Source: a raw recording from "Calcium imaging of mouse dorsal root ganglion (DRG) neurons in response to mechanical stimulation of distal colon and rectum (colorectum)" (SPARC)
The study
The authors image ex vivo ganglia still connected to the colorectum, apply mechanical stimuli (distension, mucosal shear) and then chemical stimuli, and aim to characterize colorectal afferents and locate them in thoracolumbar and lumbosacral DRGs.

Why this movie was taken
It is one of many recordings across ganglia, animals and stimuli; nobody chose it for what it shows. It films a T12 DRG from a male mouse, 20.7 weeks, zymosan group (not explained in the record). VGLUT2-Cre x Ai95D sensory neurons express GCaMP6f, brighter when calcium rises. Widefield. The stimulus, inferred from the file name, is probably graded distension (15 to 60 mmHg); onset times are not recorded. Top: fluorescence, reduced in size. Bottom: same field, aligned, lightly smoothed, showing local rise over baseline relative to surroundings (black none, white 4%); it hides field-wide changes and can light up with focus shifts, movement or debris. 175 frames, 0 to 34.8 s, about 0.2 s apart; one frame in 12 was kept, so brief events may be missed. Scale unknown; the record's pixel size and frame rate do not fit this file. Few of a ganglion's neurons serve the colon.

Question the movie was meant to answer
Do any neurons in this ganglion change calcium during the probable colorectal distension, and if so where and when?

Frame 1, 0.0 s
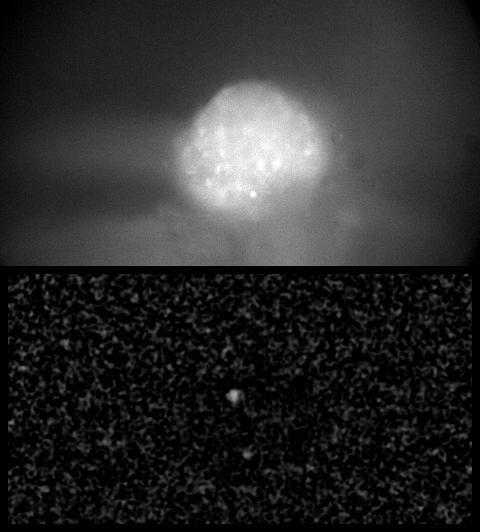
This is a T12 dorsal root ganglion, a rounded cluster of sensory neuron cell bodies, still connected to the colorectum. Each neuron sends one axon branch to peripheral tissue and another toward the spinal cord. In colonic afferents, stretch of the gut wall opens mechanosensitive channels at the endings. Action potentials then travel to the ganglion, and when they invade the soma, calcium enters, largely through voltage-gated channels. GCaMP6f reports that calcium over tenths of seconds, so it follows firing indirectly. The probable distension tests which VGLUT2-lineage neurons, few of them serving the colon, are driven this way.

Most of the ganglion shows no local calcium rise now. Its strong glow is resting GCaMP6f plus out-of-focus light from deeper cells, and the brighter somata may simply hold more indicator or more resting calcium. The exception is one soma-sized patch in the ganglion's interior that is already above its baseline, probably a neuron with raised calcium, either firing spontaneously or recovering from earlier activity. A weaker patch lies toward the lower edge, close to a very bright compact body, where slight movement could mimic a rise. With stimulus onset unknown, neither can yet be tied to the colon.

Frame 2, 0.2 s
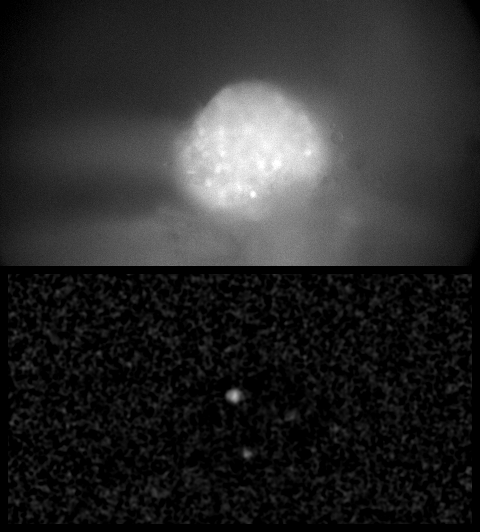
The interior neuron keeps its calcium above baseline, with little real change over 0.2 s. Its patch is still soma-sized and in the same place, rounder and slightly clearer against a quieter background, which supports a cell body over random noise. Persistence this short cannot separate continued firing from slow recovery: after a burst, GCaMP6f takes some tenths of a second to release calcium, and a DRG soma often takes longer to pump and buffer it away.

The weaker patch beside the very bright compact body also persists, so it is not single-frame noise, but a small lasting displacement or focus change could still produce it. A third, very faint patch appears in the ganglion, among the brighter somata on the side away from the interior neuron. It barely exceeds the flicker, so I would not call it a response yet. No other neuron is clearly recruited, and nothing here marks the start of distension.

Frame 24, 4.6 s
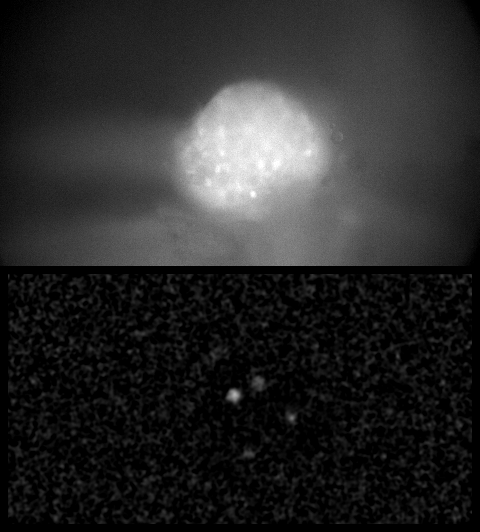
Two more neurons probably accumulate calcium, each only slightly. A soma-sized patch beside the persistently raised interior neuron is new: it appears by 2.8 s, wavers near 3.2 s, then strengthens from 3.6 s to now. The faint third patch, which lies between the two bright somata and the ganglion's nearby lobe, sinks into the flicker by about 2.2 s, returns by 3.0 s and becomes a compact spot that peaks near 4.0 to 4.2 s and is already slipping at 4.6 s. A build-up over one to two seconds would fit repeated spikes, each adding calcium faster than the soma clears it.

Their similar timing could reflect shared drive, but the ganglion stays still throughout, with no tug of the kind a distending gut could pass to it, so early distension is not supported. A slow focus drift could still brighten some cells together. The patch beside the very bright body weakens by 4.6 s, which could be calcium recovery or that same drift. The interior neuron stays raised for over 4 s with no clear decay, favouring sustained firing or very slow clearance over recovery from one brief burst.

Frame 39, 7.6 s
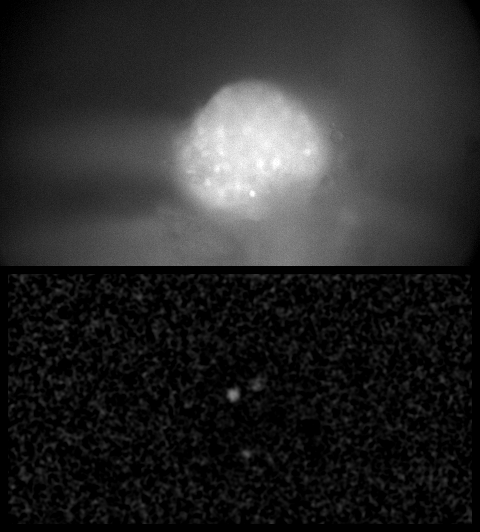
The gut probably begins to distend now, and the neurons already active do not build on it. The ganglion and the tissue beside it shift together at 5.0 to 5.4 s, by about a twentieth of a soma's width, and stay displaced. A second distension recording of this ganglion shifts in the same second, and a similar preparation used pressure steps of 5 s (PMC6513768), so the shift probably marks the first step, pulling on the attached tissue.

The neuron beside the persistent interior one peaks at about 5.0 s, before the shift is complete, then settles to a fainter level that lasts to 7.6 s, as if spiking subsides while pumps and buffers remove calcium. The third patch falls from its peak near 4.2 s into near-flicker by about 5.8 s, a decline of over a second that suits clearance after a brief burst. The interior neuron drops by about a fifth and stays raised, so ongoing firing or very slow clearance both still fit.

The patch beside the very bright body stays faint but present. No soma starts to rise after the shift, so a low-threshold response is not evident here.

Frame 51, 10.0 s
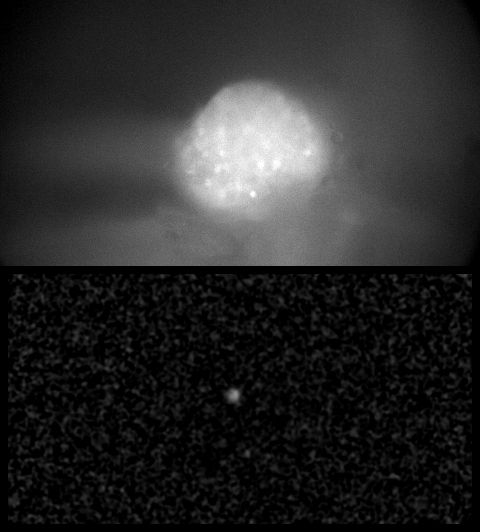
The neuron beside the persistent interior one returns close to baseline, probably because its firing stops and pumps and buffers clear the remaining calcium. Its patch does not simply keep fading: it is slightly clearer around 7.8 to 8.4 s, still present at 8.8 s, and drops mainly between 9.2 and 9.8 s, ending barely above the flicker. That uneven course could mean a few more spikes before it fell silent. The patch beside the very bright compact body weakens over the same second, so a shared slow focus change is possible, although the ganglion does not move sideways until the fall is nearly over.

At 9.8 to 10.2 s the ganglion moves back most of the way toward its starting position, about 5 s after it was displaced. That probably marks the release of a first distension step. The interior neuron stays raised across the release, so its firing or slow calcium plateau does not depend on the presumed pressure. With one candidate lost and none convincingly gained while the ganglion was displaced, distension-driven recruitment is not evident.

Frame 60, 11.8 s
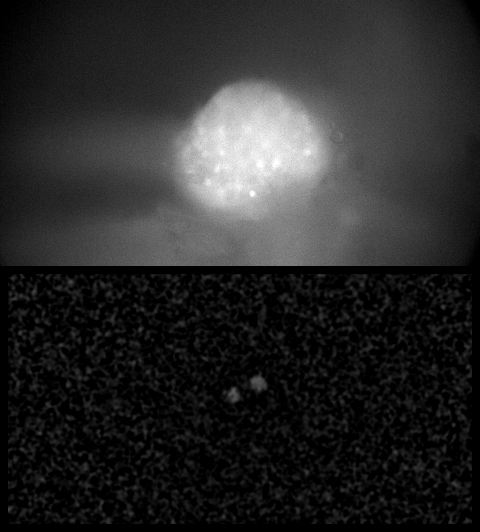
A neuron beside the persistent interior one probably fires a new burst, loading its soma with calcium. It is probably the same neighbour that nearly fell silent by 10.0 s. Its patch stays faint from 10.2 to 11.2 s, then climbs from 11.4 s and at 11.8 s matches the interior neuron. A few spikes followed by a denser volley could produce this, because calcium entry through voltage-gated channels would outrun clearance.

The ganglion shifts sideways again at 11.6 to 11.8 s, probably as a second distension step begins, so this rise coincides with the presumed stretch to within a few tenths of a second. It may start slightly before it, however, and the same cell rose earlier with no shift at all, so spontaneous firing fits as well. A soma among the brighter ones across the ganglion also shows a weak rise at 11.0 to 11.4 s, before the shift.

The interior neuron loses almost half its signal over the interval, mostly by 10.6 s, as if its firing slows and pumps gain ground. The patch beside the very bright body drops out as the ganglion shifts, which keeps movement a likely explanation for that site.

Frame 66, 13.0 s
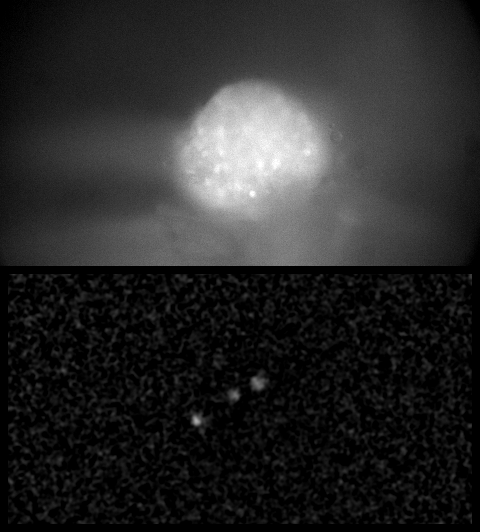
A third neuron, among the brighter somata across the ganglion from the interior pair, probably begins firing in earnest. Its soma is barely above the flicker at 11.8 s, faint at 12.0 s, clear by 12.2 s and then climbs to become the strongest of the three by 13.0 s. Such a build-up over a second fits a spike train that brings in calcium faster than the soma clears it. It is not the cell that flickered near 4.6 s, which lies on the other side of the ganglion near the two bright somata.

The interior pair strengthens at the same time, each member by roughly a third, and a faint spot appears beside one of the two bright somata. The ganglion completes its sideways shift by about 12.0 s and then holds still without losing sharpness, so neither focus nor movement readily explains a climb that continues for another second.

Several cells gaining calcium within about a second of the presumed second step is the best hint yet of shared drive. Stretch crossing their thresholds could do this, but these rises began at different moments, one of them weakly before the shift, so coincident spontaneous firing remains possible.

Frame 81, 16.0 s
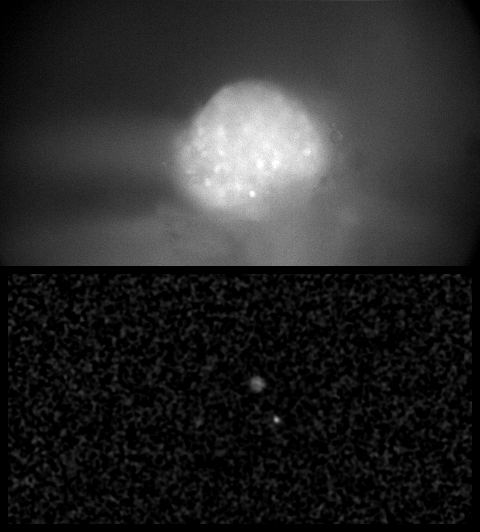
The third neuron, among the brighter somata, stops firing or nearly so, and its soma clears the calcium. Its signal falls from 13.0 s, is less than half by 14.6 s, lingers at that level through 15.8 s and is faint at 16.0 s. A one-second rise followed by a fall over about three seconds fits a short burst, then removal by pumps and buffers, so my "in earnest" was too strong. The ganglion stays displaced the whole time, so if stretch drove this cell, it adapted while the stretch continued. The interior pair separates: the nearer cell weakens and is almost lost by about 15.6 s, while the farther one holds, probably through continued spiking or slow clearance. That contrast argues against one focus change dimming everything.

A fourth site becomes active beside one of the two bright somata, faint at 15.2 s and sharp by 15.8 to 16.0 s. It is smaller than the other patches, but it brightens as a separate compact body while the ganglion is still, so a small neuron is likelier than a moving soma edge. It starts more than 3 s into the presumed step, late for a direct response to stretch. Independent spontaneous bursts fit this staggered activity at least as well as different thresholds.

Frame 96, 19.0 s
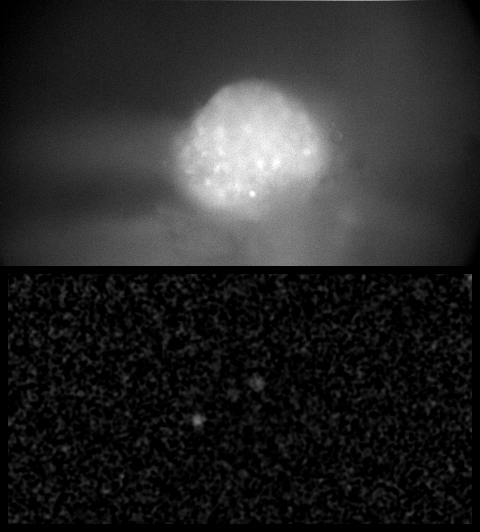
The third neuron, among the brighter somata, fires again and reloads its soma with calcium, probably without help from distension. Its signal is near baseline at 16.4 to 16.6 s, faint at 17.0 s, clear by 17.4 s and holds through 19.0 s. The ganglion moves back at 16.4 s and is displaced again only at 17.8 to 18.2 s, so this cell rises in the gap between two presumed pressure steps. A colonic contraction after release could excite it, but intrinsic bursting fits well, and the plateau suggests spikes continuing fast enough to offset clearance.

The farther interior neuron stays raised until about 18.2 s, then slowly weakens, probably as its firing slows; its nearer neighbour may be returning, though barely above the flicker. The small fourth site strengthens until about 17.0 s and fades by about 19.0 s. A fainter spot beside it rises and fades with it rather than replacing it, so the pair gives no sign of a soma edge sliding from one place to another.

A weak, brief rise appears in the lobe beyond the two bright somata at 18.0 to 18.4 s, just as the ganglion is displaced. It is too small to separate a stretch response from the movement itself.

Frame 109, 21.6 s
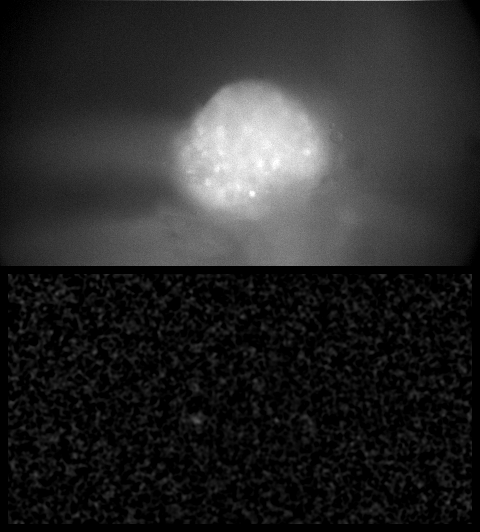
The third neuron, among the brighter somata, probably slows or stops firing after its second burst and clears calcium from its soma. Its signal strengthens to about 19.4 s, stays clear through 20.4 s, then weakens but is still detectable at 21.6 s. This gradual fall over about two seconds resembles the decline after its first burst, so a repeated cycle of calcium entry and slow removal fits better than a sudden shift of the tissue.

The farther interior neuron fades sooner, weak by 19.8 s and almost lost in the flicker by 20.4 s, and its nearer neighbour does not build on its hint of a return. Neither member of the interior pair is now clearly raised, for the first time in the movie, so their long activity was not a fixed bright spot.

Both active neurons quiet while the ganglion stays displaced, so falling gut pressure is an unlikely reason. Adaptation to a held stretch or the end of independent spontaneous bursts fits better, and the third neuron's burst began before this presumed step. The small site beside the bright soma shows a weak return from about 21.0 s; no other soma shows a convincing rise.

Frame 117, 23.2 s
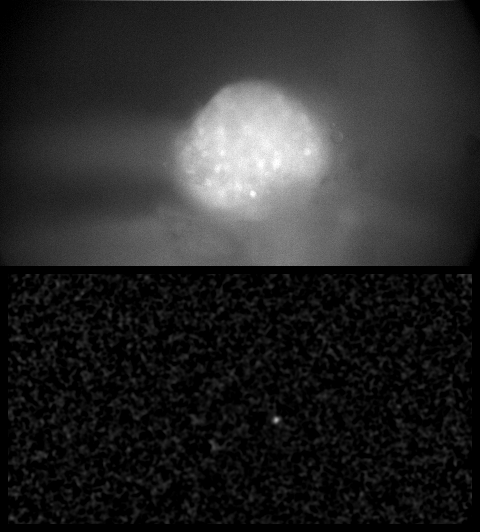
A small neuron beside one of the two bright somata probably starts firing, so calcium enters its cell body faster than it is cleared. The site is weak at 21.6 to 21.8 s, sharp by 22.2 s and still strong at 23.2 s. A jump within about 0.6 s followed by a plateau fits an abrupt volley that continues, or slow calcium clearance. It has the same centre as the small fourth site seen near 16.0 s. The bright soma beside it neither moves nor softens as the spot jumps, so a firing neuron is more plausible than a shifting edge or a drifting particle.

The ganglion moves back at 22.8 to 23.0 s, probably as a third distension step is released. The small cell therefore rises about 4 s into that step and stays high across the release, which does not look like a direct response to pressure; its burst near 16 s also began late in a step. A slow effect of held stretch, or independent spontaneous firing, could do this.

The third neuron keeps clearing calcium and is weak by 23.2 s, so the two cells move in opposite directions. A very faint patch near the third neuron, present since about 22.4 s, is not yet an event.

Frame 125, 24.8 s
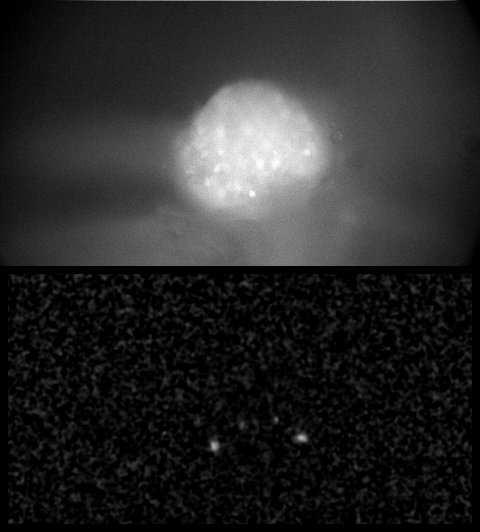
Two soma-sized sites probably take up calcium in turn, the clearest near-coincident recruitment so far. The faint patch near the third neuron is now an event: it builds from 23.4 s, is clear by 23.8 s, dips slightly, then strengthens through 24.6 to 24.8 s, as a spike train outrunning clearance would do. A second site, in the lobe beyond the two bright somata, is barely above the flicker at 24.2 s but strong by 24.6 s, fitting an abrupt volley.

The ganglion is displaced again at 24.4 to 24.6 s, probably by a fourth distension step. The lobe neuron's jump coincides with it, and this site also gave a weak rise at the previous displacement, so it is the best candidate yet for an afferent with a high stretch threshold. The cell near the third neuron began rising a second earlier, so stretch cannot have started it.

The small site beside the bright soma weakens after 23.4 s, probably because firing stops and pumps clear its calcium. A faint patch between these sites is weak but persists, and could be another soma.

The ganglion does not lose sharpness. However, the lobe site is elongated, lies near the ganglion's edge and rises with the shift, so movement remains an alternative there.

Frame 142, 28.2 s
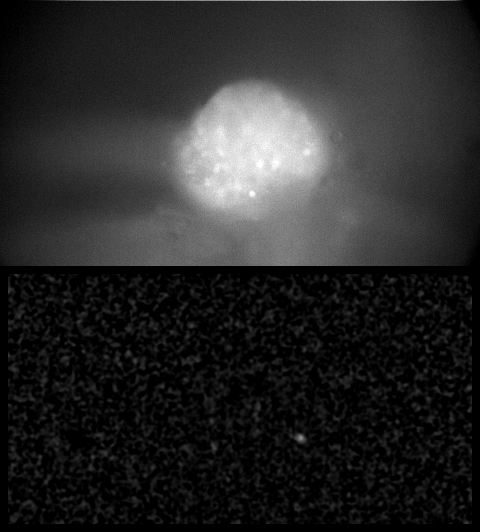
Two neurons that began loading calcium close together now follow separate courses, so one common drive does not set their firing moment by moment. The soma near the third neuron keeps gaining calcium until about 25.8 s, stays high at 26.4 s, then falls through 27.0 s and is barely above the flicker by 28.2 s. That fits a spike train of about two seconds, followed by removal through pumps and buffers.

The lobe neuron dips at 25.6 to 25.8 s, just as the other peaks, then reloads from 26.0 s, is strongest around 26.8 to 27.0 s and is still raised but declining at 28.2 s, as a second volley would do. The ganglion is displaced but motionless throughout, so this second rise and fall is hard to blame on movement, and its rounder, fixed signal makes a cell body likelier than the moving edge I considered at 24.8 s.

Both signals decline while the presumed step is still held. Two colonic afferents with different adaptation could behave this way, but so could spontaneous bursting. A weak patch between them, in the ganglion's interior, peaks near 25.0 s and fades by about 26.4 s, perhaps a third cell firing briefly.

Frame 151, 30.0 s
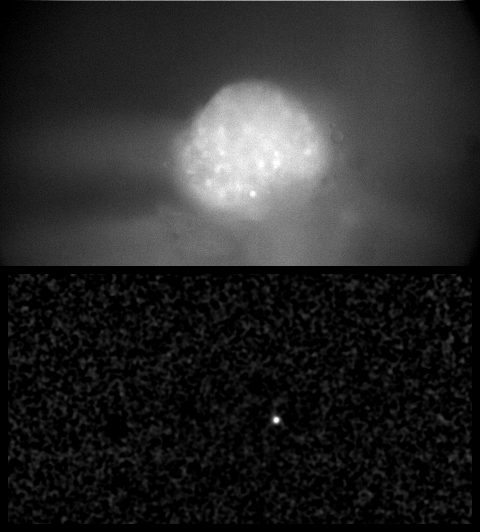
A small neuron beside one of the two bright somata probably fires its strongest burst so far, loading its cell body with calcium. The spot is absent at 28.4 s, faint at 28.6 s, clear by 29.0 s and very bright from 29.4 to 30.0 s. A rise over about a second with no decline yet fits a dense spike train that continues, or slow clearance. Its centre matches the small site active near 16 s and 22 s.

The ganglion moves back at 29.4 to 29.6 s, probably as the fourth distension step ends. The burst begins nearly a second before that, so the movement did not create it, and it continues after the release. All three bursts begin about 3 to 4 s into a presumed step, so their spacing of six to seven seconds matches the spacing of the steps. A slow effect of held stretch or a delayed gut contraction could produce that, but the first step brought no such burst, and three events could line up by chance.

The lobe neuron clears its calcium meanwhile and is only just above the flicker from 29.6 s, so the two cells again move oppositely. The bright somata stay as sharp as before, which makes movement at the neighbouring soma's edge less likely.

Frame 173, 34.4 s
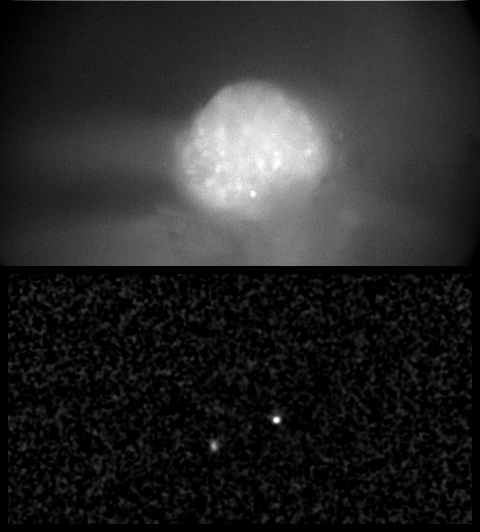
The small neuron beside the bright soma keeps its calcium high for more than four seconds, probably through continued firing or very slow clearance. Its spot stays compact and in place from 30.0 to 34.4 s. Although its centre reaches the display's ceiling, the unprocessed fluorescence there also holds at about 6% above baseline with no decline. The ganglion has been back near its undisplaced position since about 29.6 s, so a held stretch is unlikely to keep this cell active; spontaneous firing or an after-discharge fits better. A separate shear recording of this ganglion shows the same spot already raised at its start and fading over 20 s, which favours a resident cell over a settled particle.

A second neuron, among the brighter somata across the ganglion, probably starts to fire. Its signal appears at 31.6 s, reaches a modest peak at 32.6 to 32.8 s, eases by 33.6 s and climbs again to be clear at 34.4 s, as a few spikes followed by a denser volley would produce. Its position matches the third neuron's neighbour, active near 25 s, and not the third neuron itself. The ganglion is still and stays sharp, so this rise needs neither movement nor, apparently, a distension step.

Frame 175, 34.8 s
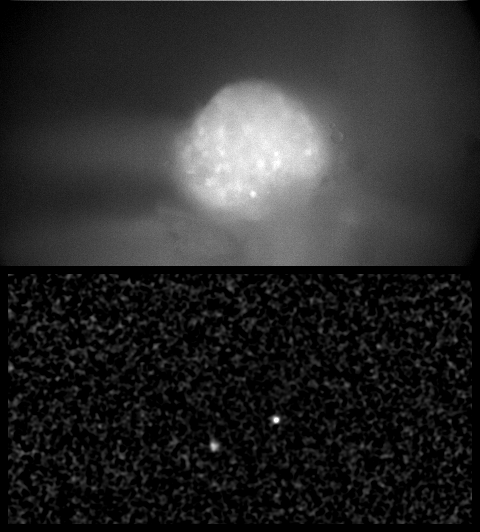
The third neuron's neighbour, among the brighter somata, is still taking up calcium, so its spikes probably still outpace clearance. Its patch strengthens by 34.6 s and slightly more at 34.8 s, but 0.4 s is too short to tell continued firing from a burst just ending. The small neuron beside the bright soma stays high, with no visible decline. No other soma rises above the flicker, which is stronger in this last frame.

The recording therefore ends with two sites active about 5 s after the ganglion last moved back, when the gut is probably no longer distended. Over 34.8 s, a handful of sites probably reflect neurons whose calcium rose and fell, staggered and mostly on separate courses, while most of the ganglion showed no local rise. That sparseness fits the few colonic afferents expected here. But no soma rose with each of the four displacements that probably mark distension, and much of the activity began before, between or after them. Spontaneous bursting therefore explains most of it best, with the lobe neuron the leading exception.

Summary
DRG neurons carry signals from the gut wall to the spinal cord. When their spikes invade the soma, calcium enters, and GCaMP6f follows it with a lag. In this T12 ganglion six main sites rose locally, usually one to four at a time, while most somata showed no local change. One interior neuron was raised from 0 s until about 15 s, declining in stages from about 5 s. Its neighbour rose weakly from 2.6 to about 9.5 s, then more strongly from 11.4 s, and was lost by 20.4 s. A third neuron, among the brighter somata, rose at 12 to 13 s and again from 17 s, clearing over seconds each time. Its neighbour (23.4 to 28 s, and again from 31.6 s) and a lobe neuron (24.2 to 29 s) began close together, then diverged. A small site beside a bright soma rose from about 15, 21 and 28.5 s, staying high to the end. Weaker spots rose near 4 and 25 s. The ganglion was displaced sideways by a small step four times, at about 5.2 to 9.9, 11.7 to 16.4, 18.1 to 22.9 and 24.5 to 29.5 s.

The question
Partly. A few sites change in ways that look like neuronal calcium: the interior neuron (0.0 and 10.0 s), the third neuron with the interior neighbour (19.0 s), the third neuron's neighbour with the lobe neuron (24.8 s), and that same neighbour with the small site (34.8 s). The four displacements probably mark the distension steps: a second distension recording of this ganglion moves at the same times, a shear recording does not, and similar work used four steps of 5 s (PMC6513768). Against that timing, no soma rises at every step. The interior neighbour and third neuron rise around the second step, and the lobe neuron rises weakly at the third and strongly at the fourth. The other main onsets fall before a step, between steps, late in one or after the last. The movie shows where and when candidates are active, but most of it looks spontaneous, and no response to distension is proven. Pressure itself is not recorded, and the local-rise view hides field-wide change.

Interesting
1. The lobe neuron behaves as a high-threshold stretch afferent might: silent at the first two presumed steps, weak at the third, strong at the fourth. It dips and reloads within that step, and a slight rise may precede it. It lies near the ganglion's edge, so movement may contribute to its onset. Confidence that it is stretch-driven is low. Test: record synchronized pressure, repeat identical steps and include no-stimulus periods; a driven afferent should recur at the same pressures.

2. The third neuron and its neighbour each rose twice, with the third neuron's second rise in a gap between steps and its neighbour's after the last one. In a shear recording of this ganglion, the neighbour's site also rose before the stimulus. This could be intrinsic bursting, possibly relevant to the zymosan group, or drive from colonic contractions. Confidence in the repeats is high, in either cause low. Test: record colonic motility, block it with nifedipine applied to the colon only, cut the peripheral nerve, and compare control mice.

3. The small site rose three times, each about 3 to 4 s into a presumed step, but not in the first step, and the last rise outlasted the stimulus by over five seconds. It could be a small-diameter neuron with a delayed response or after-discharge, or one bursting spontaneously. Its fixed position and its return in the shear recording make a particle or shifting soma edge less likely. Confidence that it is a neuron is moderate. Test: image at full frame rate with confocal sectioning and a calcium-independent marker, and retrogradely label from the colon.

